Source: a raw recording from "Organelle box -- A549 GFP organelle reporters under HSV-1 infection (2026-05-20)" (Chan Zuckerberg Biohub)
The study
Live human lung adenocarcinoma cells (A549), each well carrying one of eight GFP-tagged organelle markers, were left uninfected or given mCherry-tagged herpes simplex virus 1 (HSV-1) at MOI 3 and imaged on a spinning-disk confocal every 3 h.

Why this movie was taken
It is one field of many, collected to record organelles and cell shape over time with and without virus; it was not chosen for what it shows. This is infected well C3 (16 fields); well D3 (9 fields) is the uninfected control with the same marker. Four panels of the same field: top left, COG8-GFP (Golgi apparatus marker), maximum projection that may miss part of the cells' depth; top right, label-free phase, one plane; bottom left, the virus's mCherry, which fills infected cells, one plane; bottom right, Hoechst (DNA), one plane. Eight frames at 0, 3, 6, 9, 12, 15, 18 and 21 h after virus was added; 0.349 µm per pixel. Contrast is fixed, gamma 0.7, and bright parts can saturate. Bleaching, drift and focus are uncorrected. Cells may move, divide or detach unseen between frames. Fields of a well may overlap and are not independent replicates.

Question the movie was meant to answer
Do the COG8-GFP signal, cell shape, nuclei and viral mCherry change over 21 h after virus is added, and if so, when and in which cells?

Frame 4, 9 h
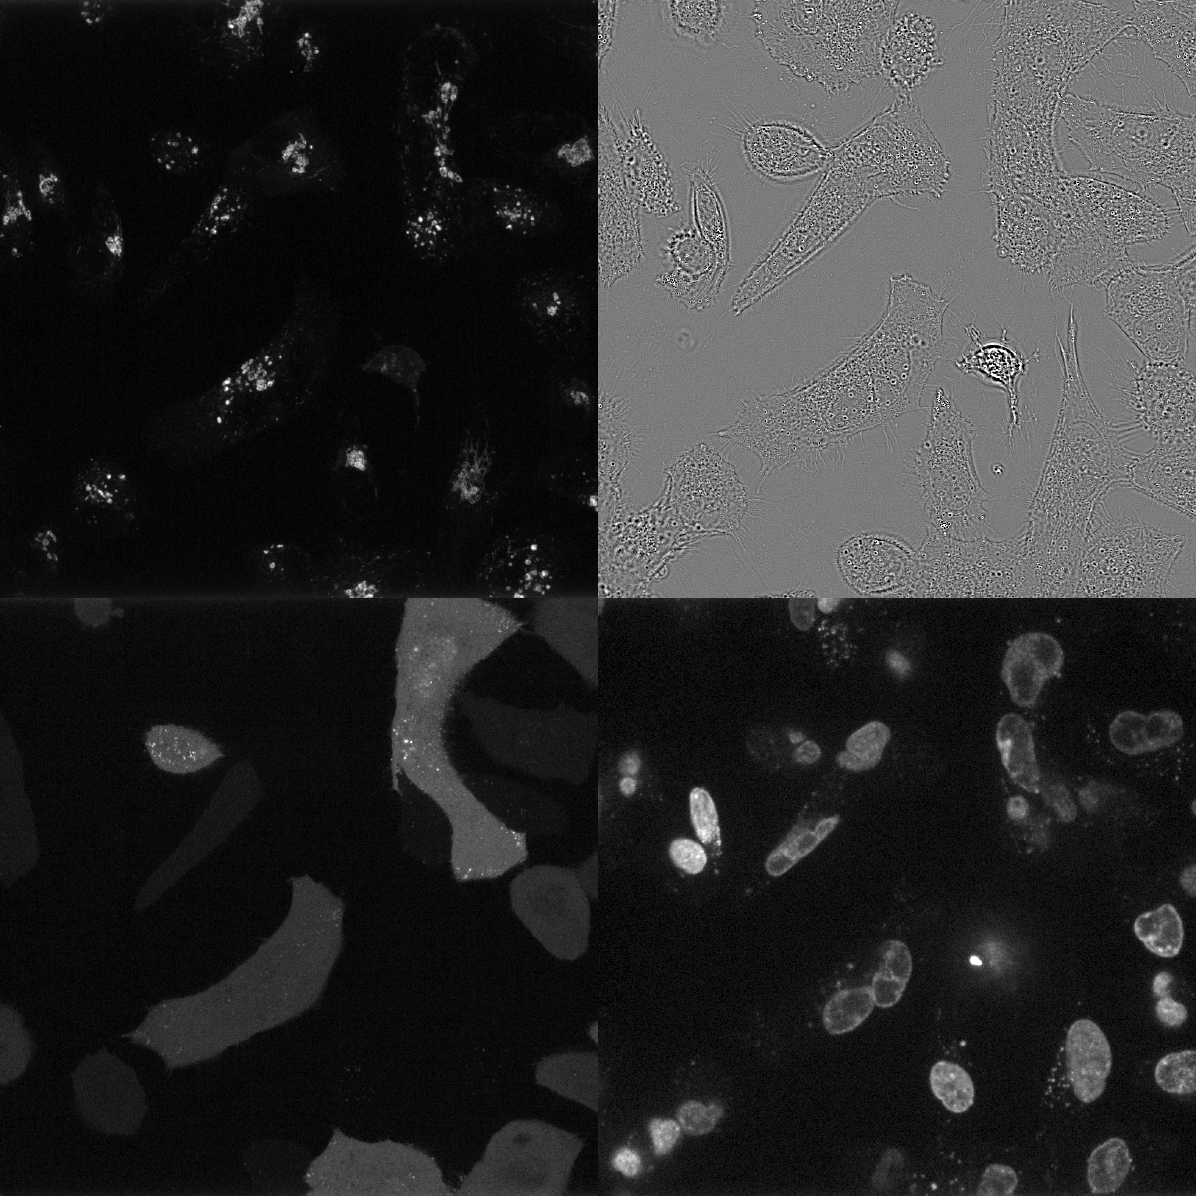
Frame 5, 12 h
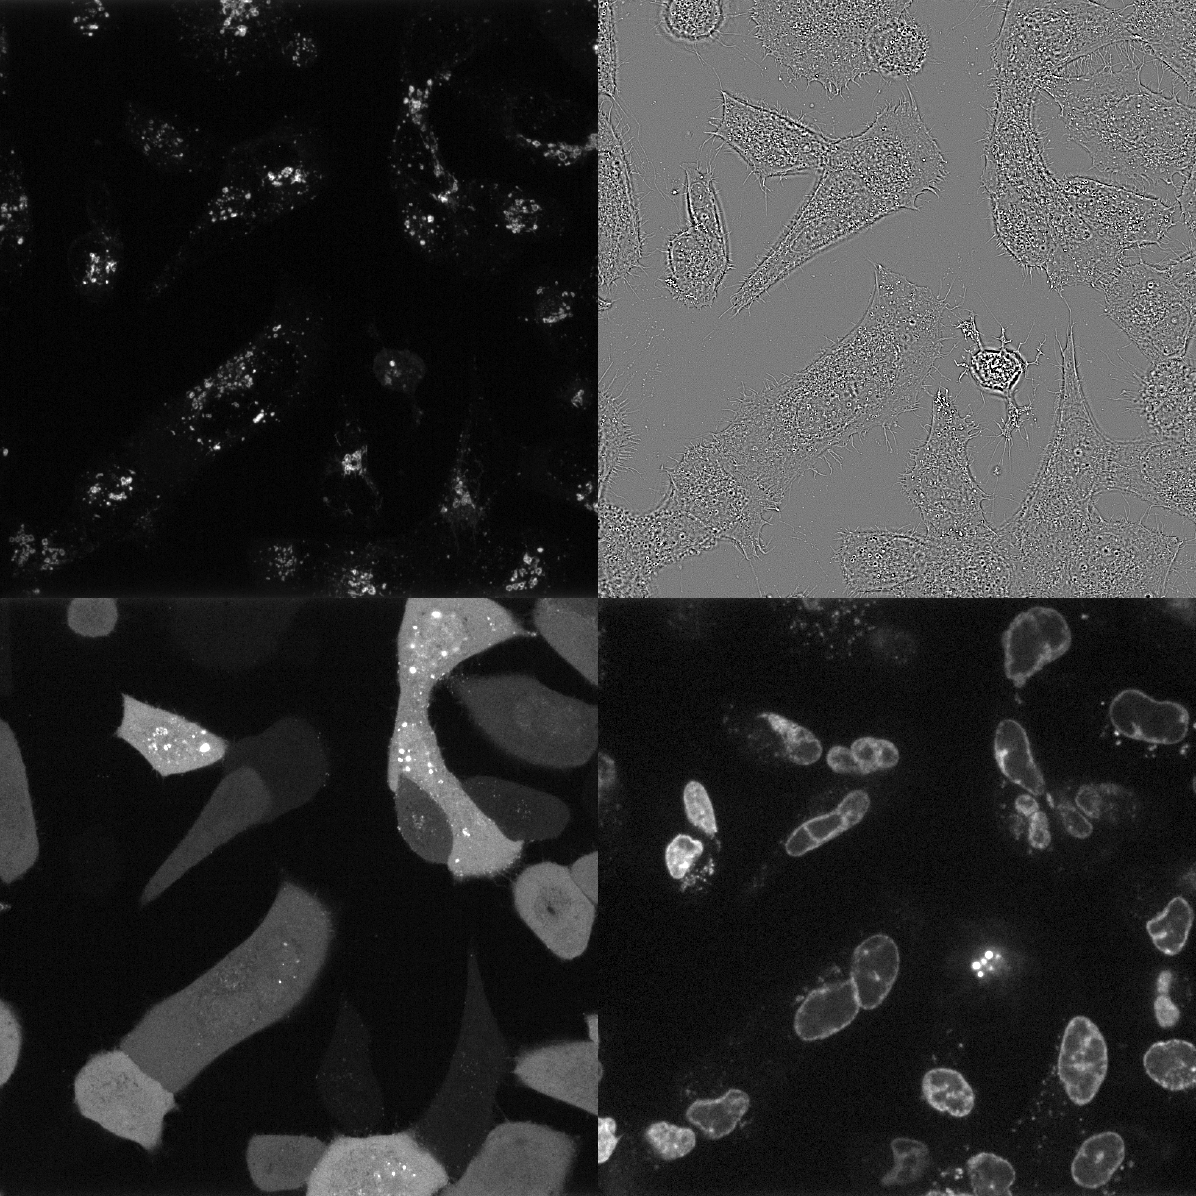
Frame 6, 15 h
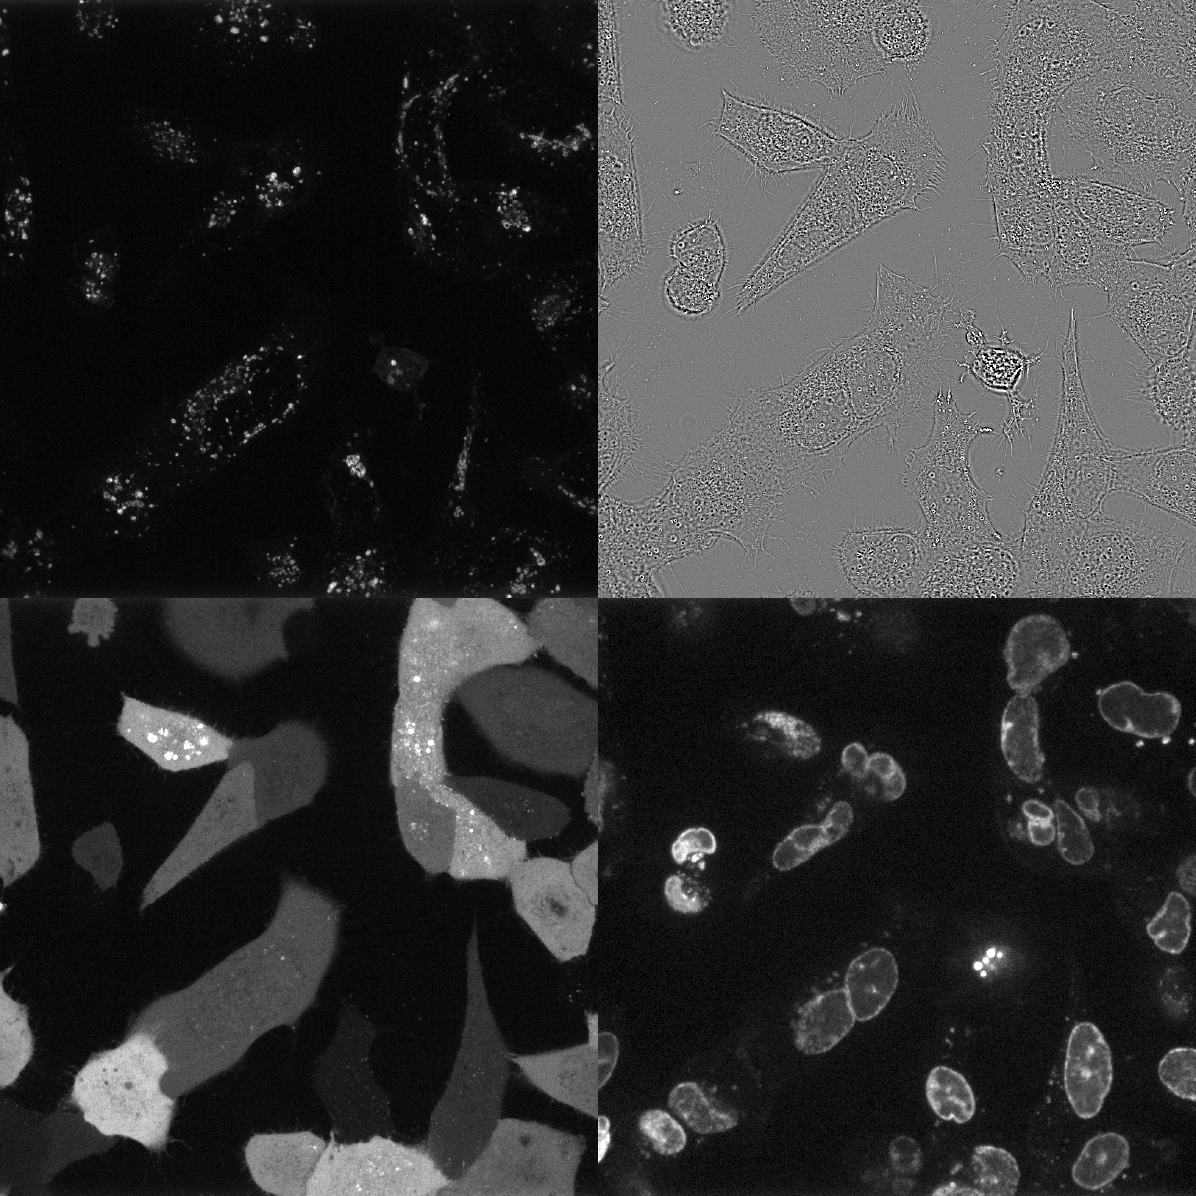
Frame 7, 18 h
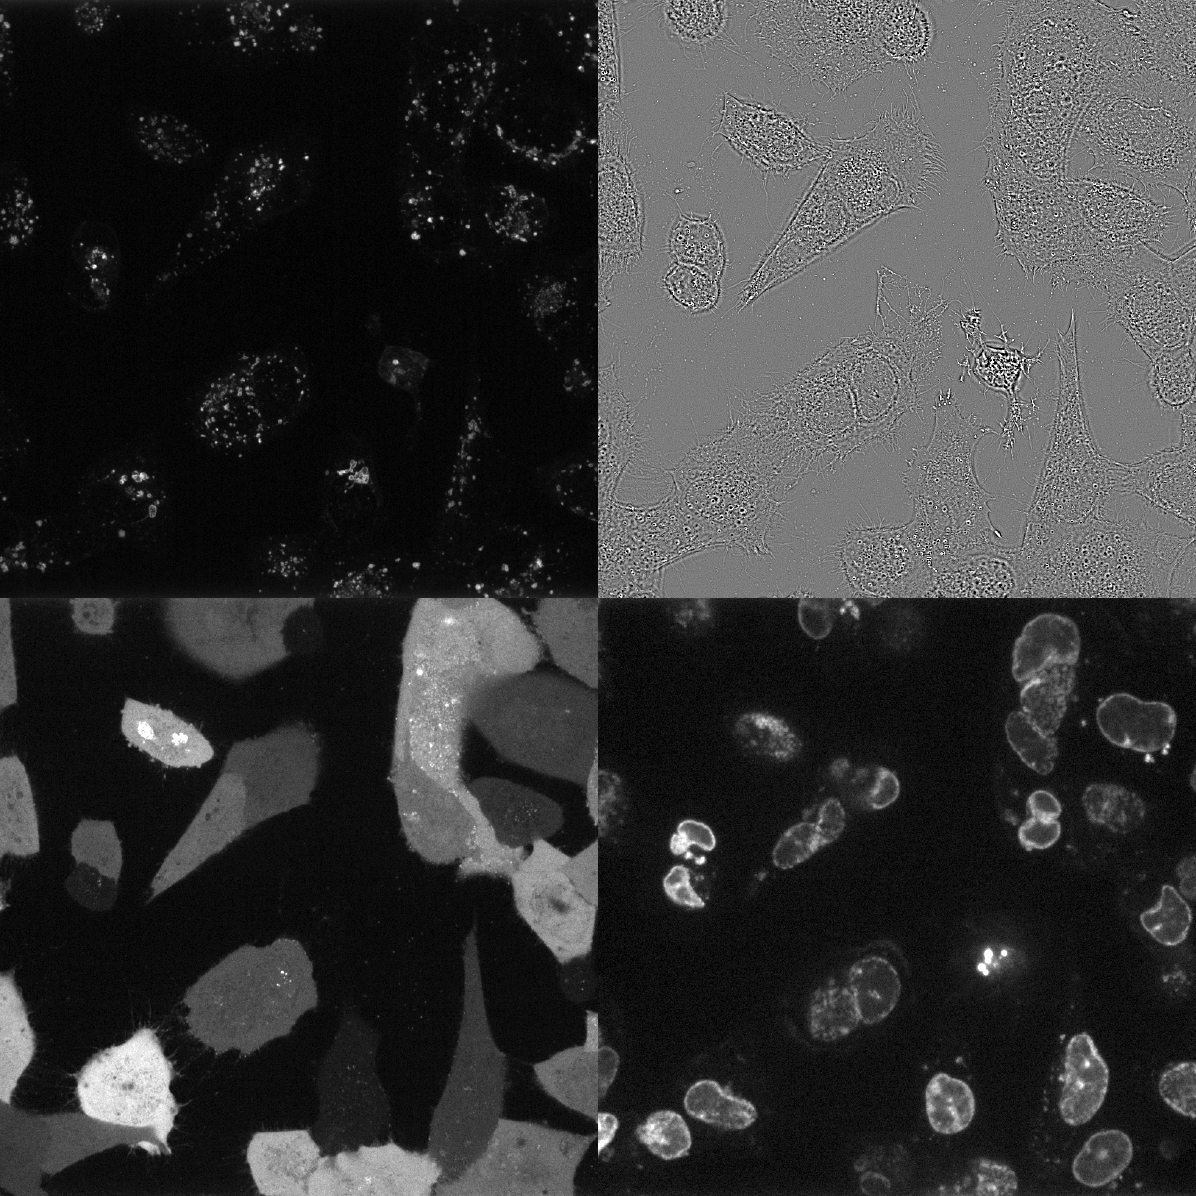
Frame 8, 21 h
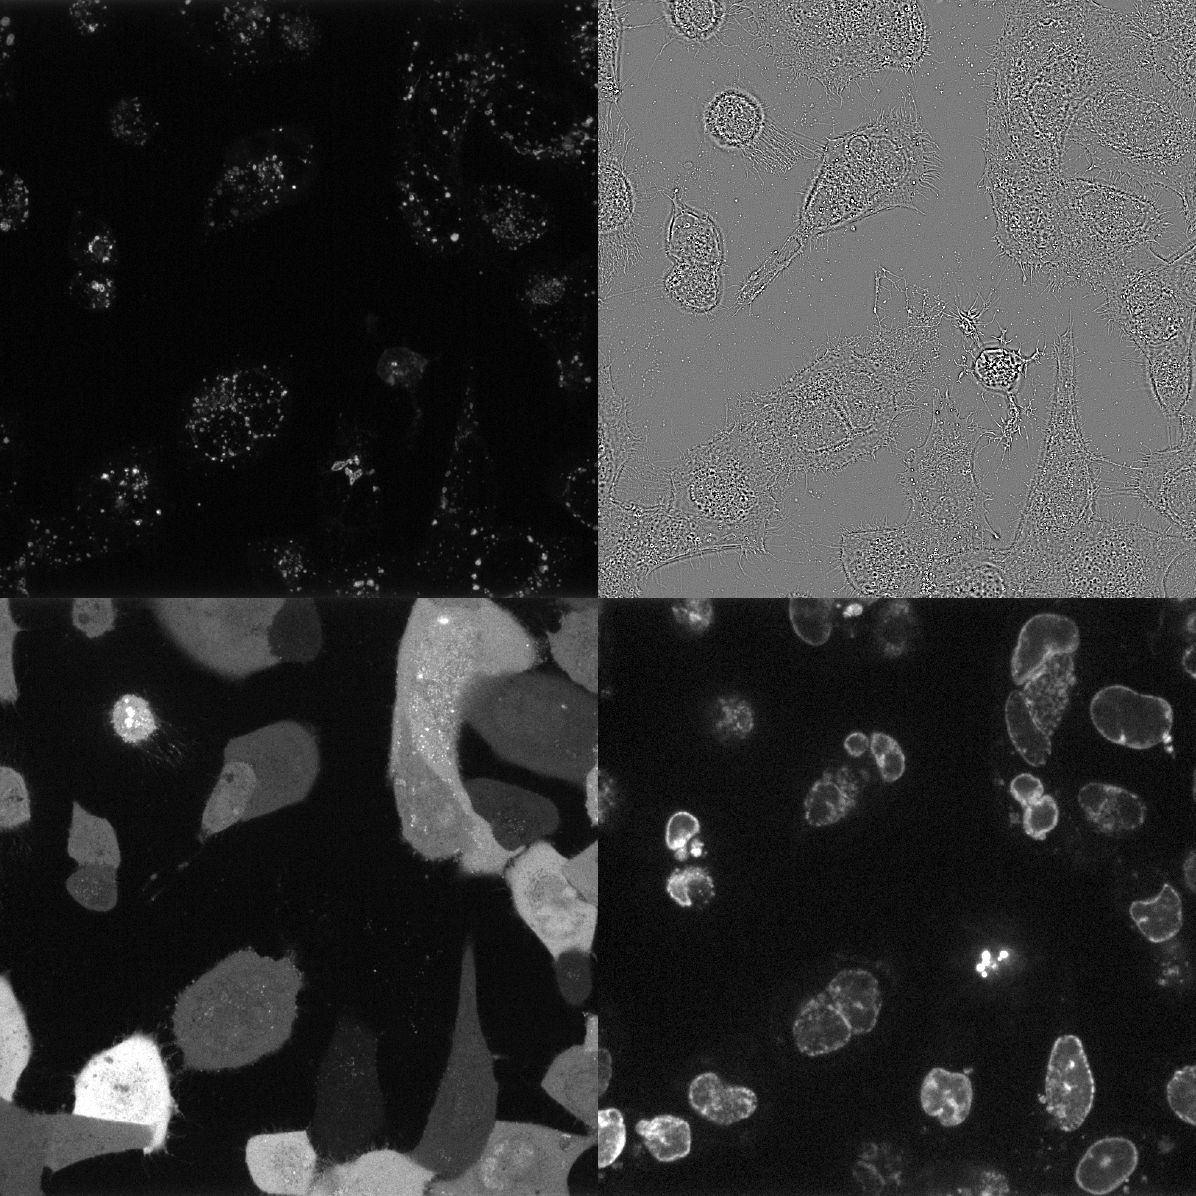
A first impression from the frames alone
Chromatin margination without Golgi dispersal for at least 9 h. In the frames, this cell's chromatin is already pressed into rims and patches at 12 h and forms coarse partitions by 21 h. Its COG8-GFP stays a compact or networked cluster throughout, and its mCherry stays low. Brighter neighbours have scattered spots. Marginated chromatin is known to accompany HSV-1 replication compartments. My inference is that nuclear takeover and Golgi breakdown can be separated, with dispersal needing late products, a higher dose of viral proteins or loss of the microtubule-organizing centre. A stalled or slow infection could also explain it.

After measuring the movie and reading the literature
Virus-altered nucleus, yet Golgi stays clustered
In one weakly herpes-infected cell the DNA was pushed aside and the nucleus swelled from 12 hours, while its Golgi loosened into a small group of rings but did not scatter by 21 hours, as it did in most infected neighbours.

What could not be tested comes first. There is no label for replication compartments, late viral proteins or the centrosome, so why this Golgi stays together is not shown. A check against the low-dose idea was mixed: at 21 h, 7 of 73 mCherry-positive cells had a largest Golgi piece above 85%, and the other six were brighter than this one.

What is seen is one cell. At 9 h its nucleus looks ordinary and it has no detectable mCherry. By 12 h its DNA forms a rim and patches; by 21 h the patches are coarse partitions and the nucleus is 37% larger. Only 7 of 176 interphase-like control nuclei reach its Hoechst unevenness. Displaced chromatin is known to accompany enlarging HSV-1 replication compartments (PMC6832731); here those compartments are inferred.

Its Golgi does not scatter. COG8 spreads only from 2.3 to 4.2 µm radius of gyration, whereas a neighbour that switched on mCherry in the same frame reached 14.6 µm and 24 pieces. But it is not intact: it opens into rings and, at stricter cut-offs, separates into 2-4 pieces by 18-21 h. A maximum projection could merge pieces at different depths, and single-plane Hoechst can alter rims, though four consistent frames and the dispersed neighbour argue against this as the cause.

The cell is among the dimmest infected ones, at or below the 4th percentile from 12 h. Without it, at 12-21 h, a compact Golgi occurs in 5 of 12 nucleus-frames at mCherry 0.02-0.05 and 4 of 95 above 0.3, while chromatin is already uneven in 11 of those 12. Of 11 tracks seen before either change, 10 had both within one 3 h frame and only this one lagged longer, with noisy thresholds. A dim cell in field_C_3_4 is similar, although its largest piece dropped to 0.49 at 15 h; a bright cell in field_C_3_12 keeps a broken but clustered Golgi. Rimmed nuclei were not seen in two uninfected fields.

The simplest account is a slow or stalled infection at a known intermediate stage. In fibroblasts the Golgi stays compact until the last of four stages, and the glycoprotein compartment fragments 1.5-5.5 h after build-up, with loss of the centrosome signal (PMC7948757). Wide variation in HSV-1 progression is published (PMC6570482). That nuclear takeover can precede Golgi dispersal is therefore expected. What is left is a single live A549 cell, with one imperfect companion, holding the state for 9 h in one well. Staining such cells for ICP8, a late glycoprotein and gamma-tubulin would decide.

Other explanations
1. True uncoupling, by a missing late product or a retained microtubule-organizing centre (about 15%). For: lasts at least 9 h; brighter clustered cells exist. Against: the Golgi is already opening. Not testable here.
2. A strict dose threshold of viral protein (about 7%). For: the binned trend. Against: bright clustered cells; at 21 h rho between mCherry and largest-piece fraction is only -0.28 (p 0.014, non-independent cells).
3. Chromatin change from stress or early death, not virus (about 5%). For: dim mCherry; 7 of 176 interphase-like control nuclei reach its CV. Against: attached cell, growing nucleus, mCherry-positive, visible rims.
4. Display or segmentation artefact (about 5%). The maximum projection cannot show vertical spread and could merge fragments at different depths, inflating the largest piece; single-plane Hoechst can make rims vary with focus. Against: sharp rings and rims in four frames, and the same projection and script show dispersal in the neighbour.

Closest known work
Nearest: PMC7948757 (opened). Same: HSV-1, MOI 3; Golgi juxtanuclear and more compact through stages 1-3, fragmented in all 12 stage-4 cells, with loss of the centrosome signal; gM compartment unfragmented for 1.5-5.5 h (mean 3.5 h, n=14); 'compact' is largest fragment at least 90% of area. Captions of Figs 3A and 5C-F indicate the closest data. Differs: HFF cells, timestamp viruses, chromatin not scored per cell in the passages read. Left as new: one live A549 cell holding this state for 9 h.
PMC9262197 (opened): U2OS, fixed; GM130 clustered early, dispersed late, with a continuum of gC distribution.
PMC6832731 (opened): chromatin margination as replication compartments enlarge, later nuclear growth; passages read do not treat the Golgi.
PMC6570482 (opened): large cell-to-cell spread in HSV-1 timing and expression, abortive cells.
PMC5572415 (opened): Golgi fragmentation in over 60% of infected neurons at 8 h, so not all; cites Campadelli 1993, not opened.
PMC10374626 (opened): single-cell state and HSV-1 progression; passages read do not report this pairing.

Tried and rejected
- Rim/core ratio alone: barely separates infected from control medians.
- Automatic order of events: the thresholds flagged 6 of 26 control tracks for chromatin and 5 of 26 for Golgi, so lags are supporting only. Among all 54 infected tracks 8 had a lag of two frames or more, including the target. Shown as images, the other 7 were mostly false starts (dim, lobed or out-of-focus nuclei) or ended with scattered or broken Golgi; none matched the target. One of them is the nucleus pair counted above as the bright field_C_3_12 cell.
- Earlier bins included three frames of the target in one bin and out-of-focus cells; recounted without the target.
- A strict mCherry threshold: rejected by bright clustered cells.
- Two scripts failed on formatting and were rerun.

